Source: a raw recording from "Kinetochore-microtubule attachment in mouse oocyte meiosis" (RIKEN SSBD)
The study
The authors ask how the stability of attachments between kinetochores (the sites on chromosomes that bind microtubules) and microtubules is controlled during meiosis I in mouse oocytes, considering Aurora B/C kinases and the phosphatase PP2A.

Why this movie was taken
It is one of several recordings of oocytes expressing different PP2A regulatory subunits (B56, B55 or PR72), each fused to three mEGFPs, apparently so that the subunits can be compared. This one is B56 according to the folder and file names; the isoform is not given and no drug treatment is stated. Left panel: confocal fluorescence, maximum projection of 17 planes 1.5 µm apart; green is the B56 fusion, magenta is H2B-mCherry (chromosomes). There is no separate kinetochore marker. Right panel: transmitted light, middle plane only. The field is 30 µm (0.068 µm per pixel). There are 66 frames about 15 min apart, 0 to 976 min; the meiotic stage at time 0 is not recorded. Three frames are missing and black. Whole-field jumps are probably microscope re-centring. Images are smoothed, gamma 0.8, with fixed contrast per channel for this movie; bleaching is uncorrected. The projection hides depth, so overlap need not mean contact.

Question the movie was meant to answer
Where is the B56 fusion in the oocyte relative to the chromosomes, and does its distribution or level change over time?

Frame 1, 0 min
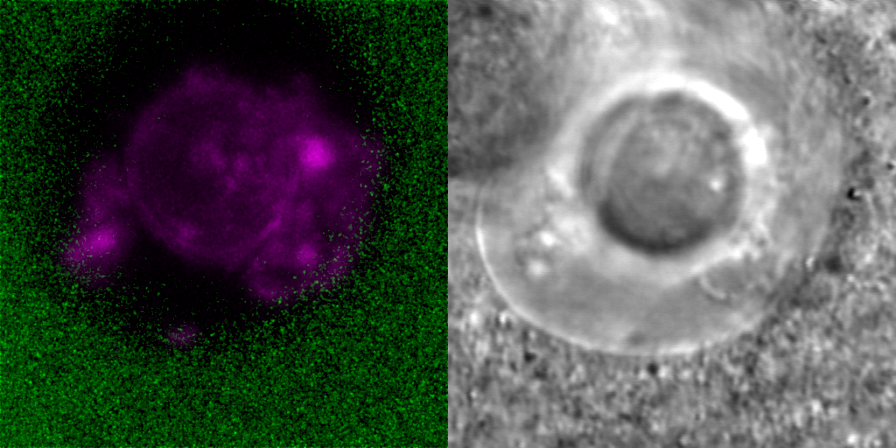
This mouse oocyte is still in prophase of meiosis I, with its large nucleus, the germinal vesicle, intact; whether it has already been released from arrest cannot be told from one frame. Transmitted light shows a smooth nuclear boundary about 24 µm across, enclosing a dense nucleolus of about 11 µm and set in granular cytoplasm. A dark, out-of-focus round body lies just outside the nucleus, probably an inclusion. H2B-mCherry marks chromatin wrapped around the nucleolus, with brighter clumps beside it that are probably pericentromeric heterochromatin. This "surrounded nucleolus" arrangement is, in other work, typical of fully grown, transcriptionally quiet oocytes that can resume meiosis.

On resumption, Cdk1 activation normally dismantles the nuclear envelope, chromosomes condense into bivalents, and a spindle assembles without centrioles over several hours. Aurora B/C phosphorylates kinetochore proteins and weakens their grip on microtubules. PP2A opposes it, with its regulatory subunit directing where the phosphatase acts. In other work on mouse oocytes, PP2A-B56 is found at the inner centromere through Sgo2 and at the outer kinetochore through BubR1 [PMC12357305], and helps stabilise attachments.

Here the B56 fusion lies in the cytoplasm as a weak, diffuse signal and is largely absent from the nucleus, with no enrichment on chromatin. The envelope therefore probably keeps most of this pool away from the chromosomes, although the faint signal limits detection of a small nuclear fraction. The movie can test whether B56 gathers on chromosomes once that barrier is lost.

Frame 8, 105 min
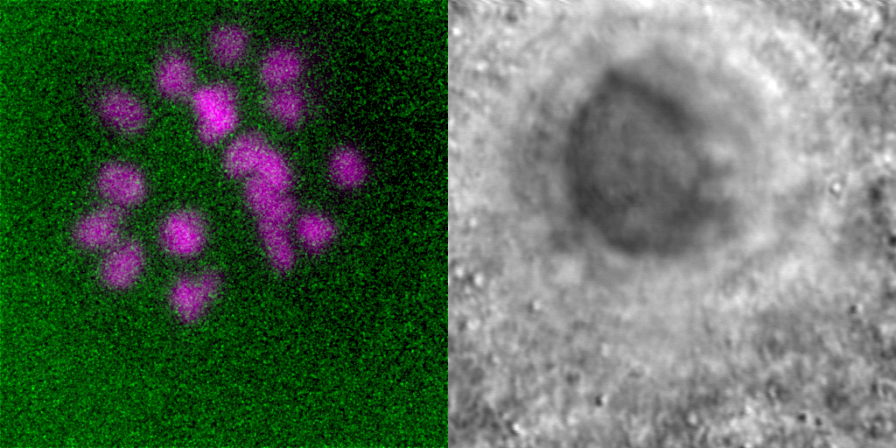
The oocyte has resumed meiosis. At 15 min the envelope still encloses a nucleus that excludes B56. By 30 min the smooth boundary and the recognisable nucleolus are gone, and the chromatin has drawn into a mass about 10 µm across, so breakdown came within the first half hour.

By 60 min the mass has opened into condensed bodies, probably bivalents, and by 105 min they have spread over about 20 µm. In other mouse oocyte studies, a growing ball of microtubules pushes chromosomes outward before the spindle becomes bipolar, which would fit, but tubulin is unlabelled here. The dark round zone among the bodies should not be taken for that microtubule ball: a similar dark body already lay outside the nucleus at 0 and 15 min and beside the chromatin at 30 min, so it is more likely an inclusion that overlaps the chromosomes in projection.

With the barrier gone, B56 now fills the space between chromosomes as a diffuse signal, with no distinct kinetochore-like spots. Its signal looks brighter at 105 than at 75 min, but it changes in step with the transmitted light, so illumination rather than accumulation is the likely cause. Access alone has thus not visibly concentrated B56.

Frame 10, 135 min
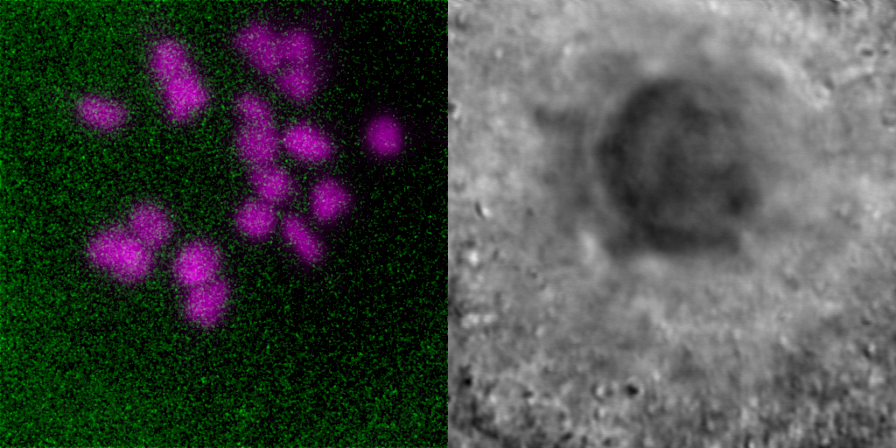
The bivalents are still being rearranged within a loose, three-dimensional shell and have not yet gathered into a belt or plate. They keep their spread of about 20 µm while changing neighbours: the chain crossing the middle loosens into separate bodies, several peripheral bodies come close together in projection, and one outlying body moves about 3 µm farther out in 30 min. Microtubule pushing and short-lived kinetochore contacts probably drive these slow movements, as in other mouse oocytes at this stage, though drift and rotation of the whole group could contribute. The dark round zone stays round, about 10 µm across in this focus, and takes no part in the rearrangement, as expected of an inclusion. It therefore says nothing about whether the unlabelled spindle has become bipolar.

B56 remains diffuse, with no spots on the bivalents. Its cytoplasmic signal falls through 120 and 135 min together with the transmitted light, so dimmer illumination explains the drop better than loss of protein. A small kinetochore pool could still escape detection.

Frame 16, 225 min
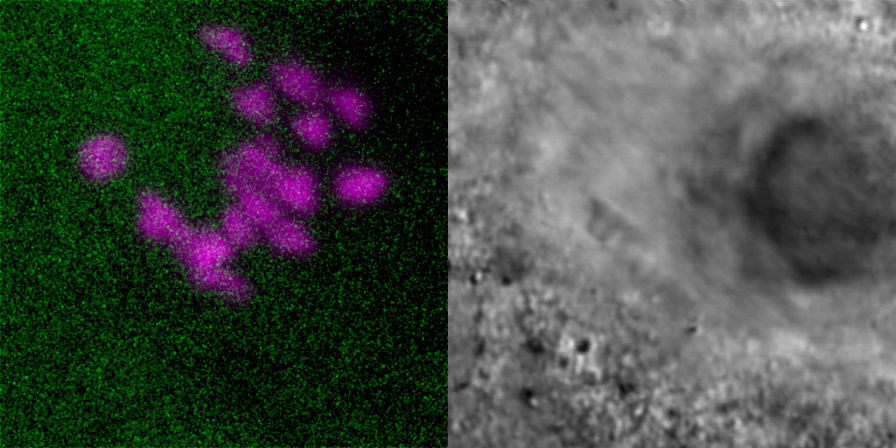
The oocyte is drawing its bivalents out of the open shell into a more compact, still irregular prometaphase group. Through 165 min they surround gaps, but from about 180 min they form an elongated band in projection, and by 225 min many crowd together with a few outliers. At 210 min several bodies are stretched roughly parallel, and some keep that direction at 225 min. This would fit kinetochores beginning to be pulled along a shared spindle axis, although tilt and overlap could mimic it. No clean belt or plate has formed.

The dark round body stays round and shifts several micrometres away from the chromosomes, which do not follow. This confirms that it is not organising them; it is probably an oil droplet left from injection, and it may shadow the fluorescence.

B56 remains diffuse, without kinetochore-like spots. Its brightening at 165 min follows the illumination and reverses with it, so the level shows no lasting change.

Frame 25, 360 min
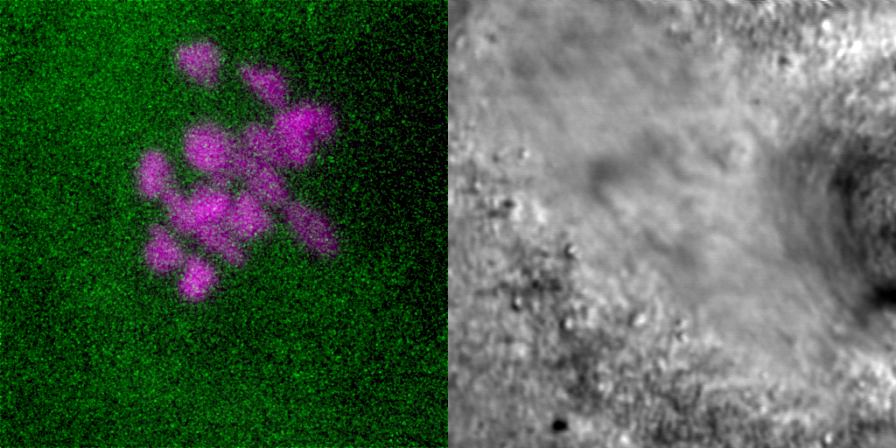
The bivalents are congressing on what is probably now a bipolar spindle, but their alignment remains loose. They draw together into an oblique band by 300 min, and an outlier closes in by 315 min. By 330 min gaps reopen, and at 360 min several bodies lie off the band, one of them stretched. Rotation or tilt could explain part of this loosening. Otherwise it fits repeated making and breaking of kinetochore attachments: in other mouse oocytes each bivalent makes several attempts at biorientation, moving back and forth, and Aurora B/C is needed for this correction [PMC7072534].

The spindle is unlabelled, but a smooth, granule-poor zone with faint striations extends across the band, roughly parallel to several stretched bivalents. This strengthens the earlier suggestion of a shared pulling axis.

B56 stays diffuse, with no kinetochore-like spots. Another B56 oocyte of this series, also dim, does show many kinetochore-like spots in meiosis I, so such a pattern can be seen with this method and is either absent or much weaker here. The brighter frames at 285, 345 and 360 min coincide with brighter illumination and give no evidence of accumulation.

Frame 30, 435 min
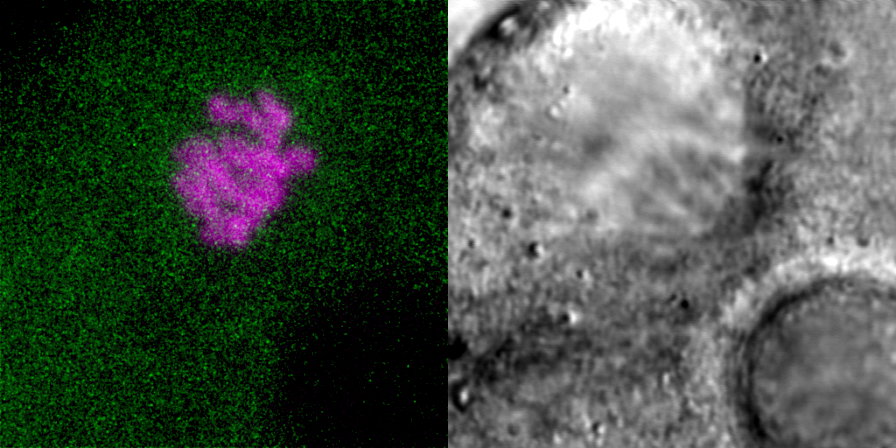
The oocyte has passed through anaphase I. At 390 min the chromosomes still form one loose group, but by 405 min two sets of small bodies stand about 12 µm apart along the smooth, striated zone, confirming that a bipolar spindle was pulling there. Separase has probably cleaved arm cohesin, releasing homologs to opposite poles. Since this happened without a tidy plate, the looseness at 360 min need not have meant immature attachment; tilt may also have exaggerated it.

By 420 min only one set is visible, and it contracts from about 13 to 10 µm across by 435 min as an outlying chromosome rejoins it. The other set has probably left the recentred field, and which of the two remains in view cannot be told. The cell edge is now nearby and a dark band crosses the cytoplasm beyond the set, perhaps part of a furrow, but polar body separation is not clear.

In other work, PP2A-B56 recruited by Sgo2 also protects centromeric cohesin through anaphase I [PMC12357305], yet B56 shows no spots here. Its cytoplasm-wide brightening at 405 min follows brighter illumination and reverses with it.

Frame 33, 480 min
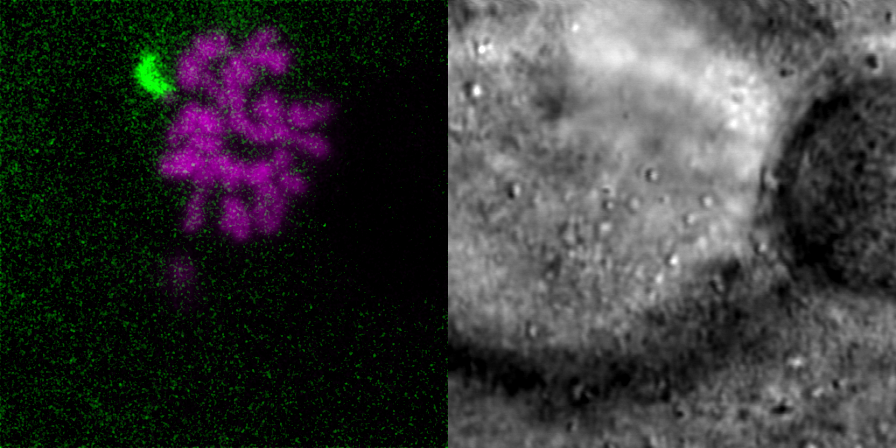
The chromosome set in view stays packed in a mass about 10 µm across through 465 min, then opens by 480 min into resolvable bodies spread over roughly 12 by 14 µm, with a faint outlier beyond. This suggests a spindle being rebuilt for meiosis II, since mouse oocytes normally enter it without re-forming a nucleus. The change occupies a single frame, so tilt of the set could contribute. By 480 min a broad dark cleft curves around the cytoplasm under the chromosomes and separates it from granular cytoplasm beyond, so the cell is probably dividing into oocyte and polar body, although the projection does not show which compartment holds this set.

B56 shows its first clear local concentration: a faint spot at 450 min becomes a curved streak at 465 min and a bright crescent about 3 µm long at 480 min, brightening although the illumination falls. It begins some 12 µm from the centre of the chromosome mass and ends beside one edge in projection, without H2B. Being single and off the chromosomes, it is not a kinetochore pattern. A midbody or spindle remnant is most likely: other B56 oocytes of this series form a similar bright bar after anaphase I, which comes to lie in the cleft beside the polar body. In dividing cells, B56 is thought to shift to central-spindle KIF4A once BubR1 has left kinetochores [PMC12357305]. An aggregate is not excluded.

The sharply rimmed droplet, about 15 µm across, shadows neighbouring fluorescence, supporting the inclusion reading.

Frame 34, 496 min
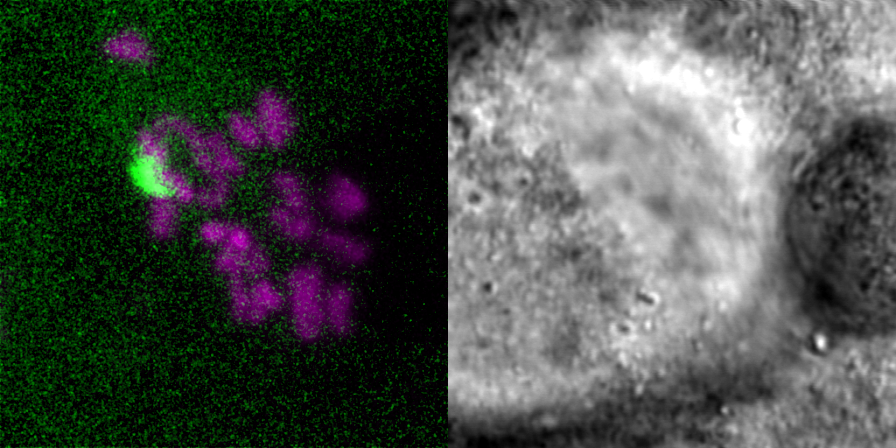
The chromosomes in view keep dispersing, probably as microtubules build a meiosis II spindle around them. The set spreads from roughly 12 by 14 µm to about 18 µm along its longest direction, with separate bodies and clear gaps. Continued opening makes tilt alone a less likely explanation for the 480 min change. The chromosomes lie largely over a smooth, granule-poor zone with faint striations, a probable spindle, but form no plate. Microtubule pushing and changing kinetochore attachments could scatter them this way. The zone lies inside a rounded compartment bounded by the dark cleft, with the droplet outside it, so some or all of these chromosomes may belong to the forming polar body; overlap in depth leaves this open. One chromosome lies several micrometres beyond the set, and whether it is the earlier outlier cannot be told.

B56 remains concentrated in one focus, now a more compact patch about 3 µm across that overlaps a loop of chromatin at the set's edge in projection. The other chromosomes carry no comparable signal, so this still does not indicate kinetochore recruitment. A midbody or spindle remnant lying close by remains the likeliest reading, with an aggregate possible. The cytoplasmic signal brightens only as the illumination does.

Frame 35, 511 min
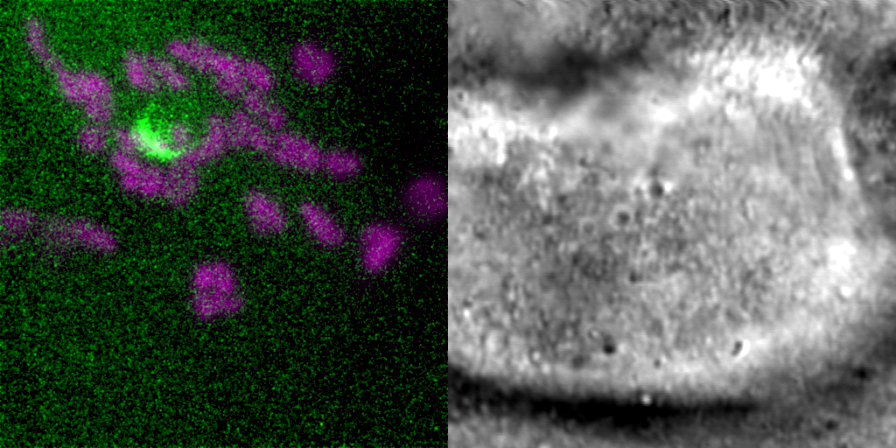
Chromosomes have not gathered onto a meiosis II plate but have scattered further, from about 18 µm to the full 30 µm field or beyond. Some form chains or tapering threads 6-8 µm long, others are isolated, compact bodies. Microtubule forces probably pull them apart and stretch some, although end-to-end overlap or movement during the stack could exaggerate this. Scattering in itself is not abnormal: in other oocytes of this series the chromosomes also scatter about two hours after anaphase I. There is also about half as much chromatin again in view, so the set lost at 420 min is probably re-entering the field.

Transmitted light now shows a broad compartment, about 20 µm from one dark cleft to the other, with a rounded side wall. This is probably the first polar body, unusually large or flattened, overlying or underlying part of the oocyte, so the two chromosome sets are mixed in projection. Steep striations persist in a smooth zone beside the scattered chromosomes, so microtubule bundles probably remain.

B56 opens from a patch into a bright crescent with a fainter partial rim, roughly 5 µm across, enclosed by chromatin. Its staying with the chromatin loop makes chance overlap less likely, and its position near the upper cleft fits a midbody or spindle remnant between the two compartments, though a vesicle or aggregate could look similar. The other chromosomes still lack B56 spots.

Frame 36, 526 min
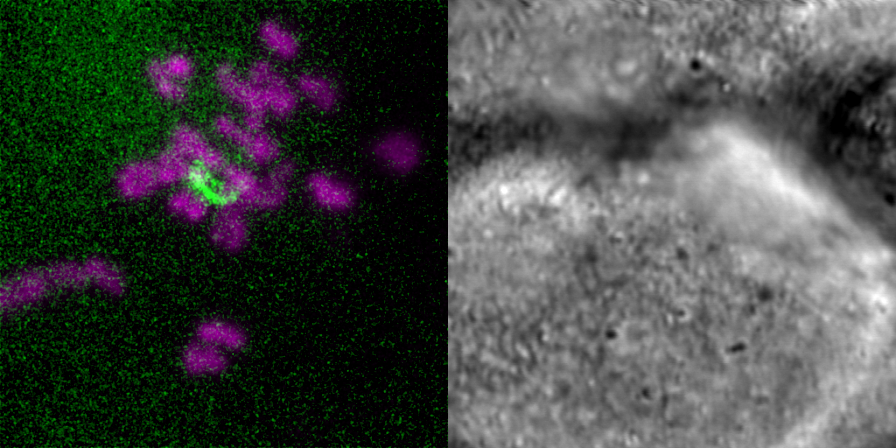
The main chromosome set has stopped spreading and draws partly together, from about 22 µm to roughly 15 µm along its longest direction. The tapering threads in it give way to shorter, compact bodies, so some had probably been stretched by microtubules and relaxed, or were overlapping chromosomes that have now rotated apart. A separate chain and a bilobed body, now two adjacent bodies, remain about 10 µm or more away, so no common plate forms.

In transmitted light, the dark cleft seen at 511 min still divides two granular regions, with diffuse B56 brighter toward the upper one, where the droplet also lies. It is probably the boundary between the oocyte and a large polar body. Chromatin projects on both sides, but the single plane cannot assign it. The striations are no longer clear in the smooth zone, through spindle change or focus.

B56 thins from a crescent and partial rim to a 4 µm arc among the chromosomes, close to the cleft. It is still one structure, without kinetochore-like spots elsewhere, and its place at the boundary fits a midbody remnant.

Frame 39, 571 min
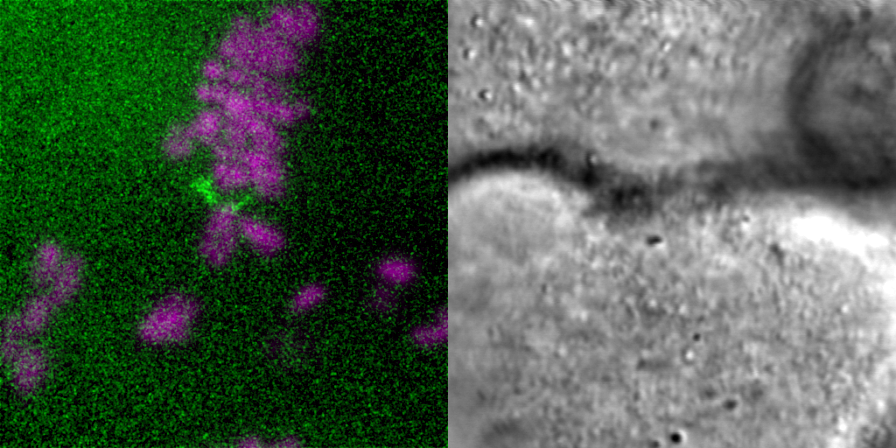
The oocyte now appears to be aligning one chromosome set for meiosis II, while the other set, probably belonging to a first polar body, stays scattered. On the droplet side of the cleft, the chromosomes draw into a band about 13 µm long and 6 µm wide. At 556 min many lie parallel across it, as expected if spindle forces align them in a plate seen nearly edge-on. On the other side, roughly half a dozen bodies or chains remain apart, so no shared spindle is organising them.

The cleft becomes better defined through 571 min and the lower compartment keeps its rounded outline, supporting a separate polar body, although an unusually large one.

The B56 arc shrinks into short, crossing fragments beside the cleft, between the plate and two chromosomes. This position favours a midbody or spindle remnant over a random aggregate, though neither is excluded. Diffuse B56 stays stronger in the upper compartment, away from the droplet's shadow, but neither set shows kinetochore-like spots.

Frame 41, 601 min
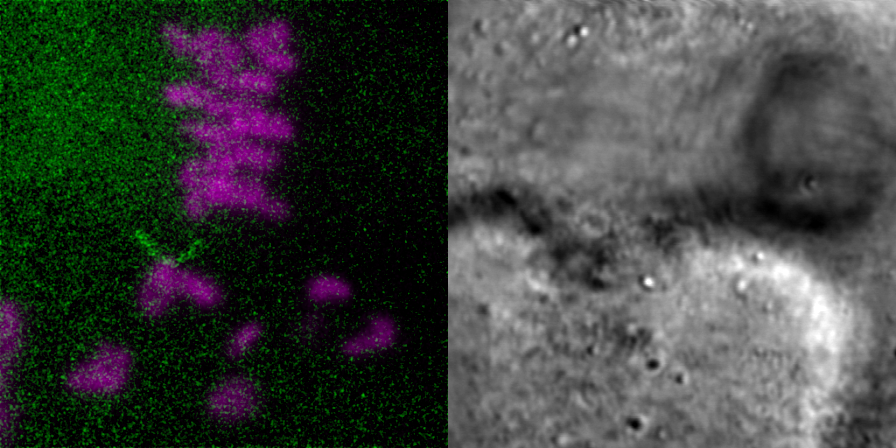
The oocyte has brought its retained chromosomes into a clear, probably metaphase II, plate. The set is still about 13 µm long, but the crowded band now resolves into elongated bodies stacked side by side, their long axes across the plate. This is expected when sister kinetochores are pulled toward opposite poles. A smooth zone spans the plate in transmitted light, so the unlabelled spindle probably lies roughly parallel to the cleft, as mouse meiosis II spindles usually lie parallel to the cortex. The plate's slight turn is shared by the other set, so it reflects rotation of the whole cell.

The other chromosomes keep nearly the same arrangement among themselves, showing little sign of active sorting. The cleft persists and the lower compartment's rounded edge is in view, supporting a separate, large polar body.

The B56 fragments, now a thin V, remain at the cleft above the two nearest chromosomes as the gap to the plate widens. This fits a midbody remnant, though an aggregate stuck there is possible. Even aligned chromosomes show no B56 spots.

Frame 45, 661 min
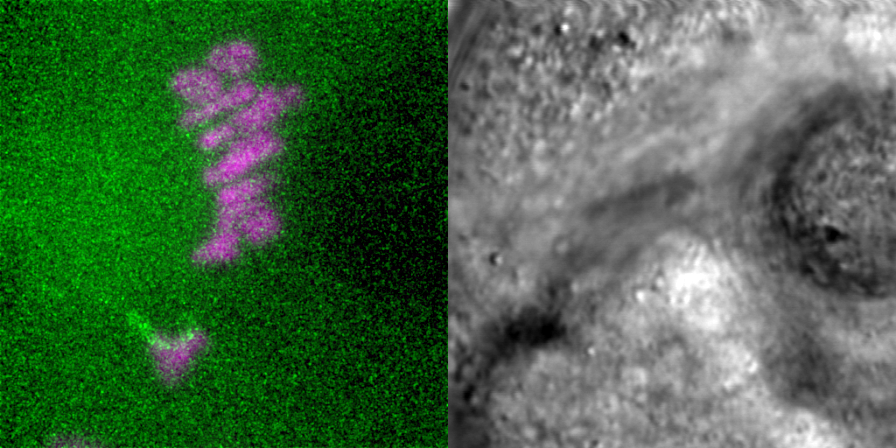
The oocyte is holding its meiosis II chromosomes in a plate rather than separating the sisters. No anaphase begins over this hour, as expected of metaphase II arrest, which in other work depends on Emi2 blocking the APC/C. The plate is not static: its chromosomes loosen into distinct bodies along about 15 µm and progressively tilt together, while the plate keeps nearly its original direction. The smooth spindle zone and the cleft tilt the same way, so the spindle has probably turned with the neighbouring cortex, and projection may account for the sheared look.

The polar body's chromosomes slip from view, several fading almost in place. With the altered transmitted-light focus, this suggests movement out of the imaged depth more than chromatin loss.

Diffuse B56 rises in both compartments, roughly doubling from 601 to 661 min beyond what illumination explains. It is the first rise that does not track the transmitted light. Accumulation is possible, but H2B on the plate brightens by about a third over the same hour, so a change in depth probably contributes. The V persists, still attached to polar-body chromatin in projection; the plate shows no B56 spots.

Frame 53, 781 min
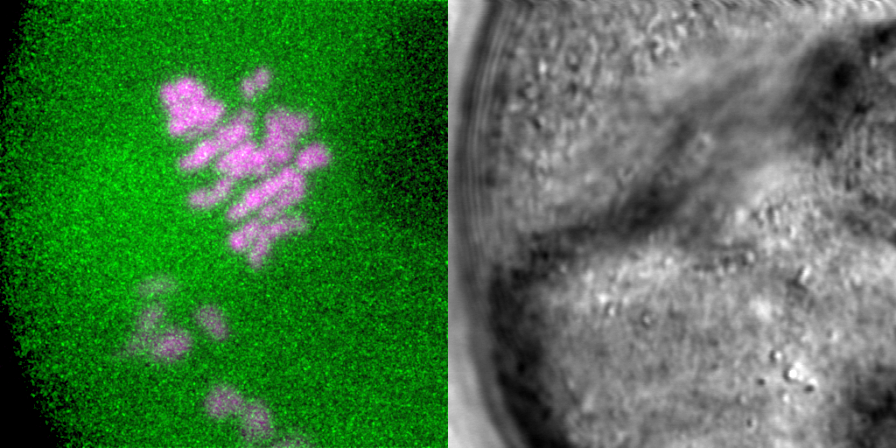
The oocyte is still holding its sister chromatids together in metaphase II: over two hours the plate never splits into two sets. Individual chromosomes keep shifting within it; one stands several micrometres off at 721 min and a small one lies at the edge at 766 and 781 min, as expected if kinetochores keep adjusting their grip. The plate tilts until it lies more nearly across its chromosomes' long axes, so the earlier shear was probably largely a matter of viewing angle. The cleft now reaches the cell margin, supporting a boundary with the large polar body, and the polar body's chromosomes reappear, confirming that they had mostly left the imaged depth.

The B56 V breaks up: by 691 min its brightest arc lies on the far side of polar-body chromatin, at 721 min only small remnants are left, and from 736 min no focus is visible. It stays with the polar body's chromatin throughout, as a midbody remnant kept by the polar body would, although a vesicle or aggregate is possible; it may have dispersed or left the imaged volume. Diffuse B56 rises further in both compartments through 781 min, still beyond the illumination swings, so real accumulation is possible. H2B on the plate brightens too, so the cell's movement in depth probably contributes. The plate still lacks B56 spots.

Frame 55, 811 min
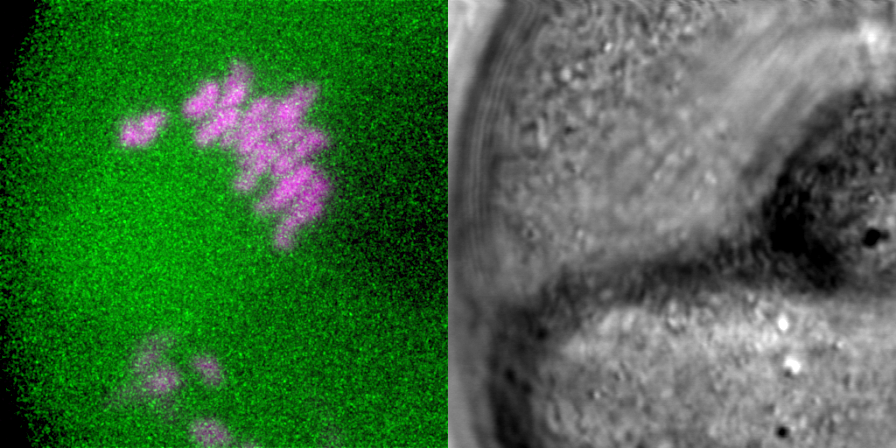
The oocyte remains arrested in metaphase II, but the grip on one chromosome seems insecure. By 811 min a chromosome stands about 4-5 µm off the plate toward one presumed spindle pole, probably the one that sat at the plate's corner at 796 min. The others stay side by side as one set, so this is not anaphase. A pull from one pole, or a failed and corrected attachment, could explain it, though tilt may exaggerate the distance. Striations through the smooth zone are again distinct and run along the chromosomes' long axes, supporting a bipolar spindle that crosses the plate.

The cleft swings toward the horizontal and meets the rounded, dark droplet beside the spindle, which looks granular because cytoplasm at other depths overlies it. B56 fluorescence is weaker over it, as it has been around the droplet since meiosis I.

Diffuse B56 dims from 796 to 811 min only as the illumination does; allowing for that, its raised level is unchanged. Neither the plate nor the displaced chromosome shows B56 spots.

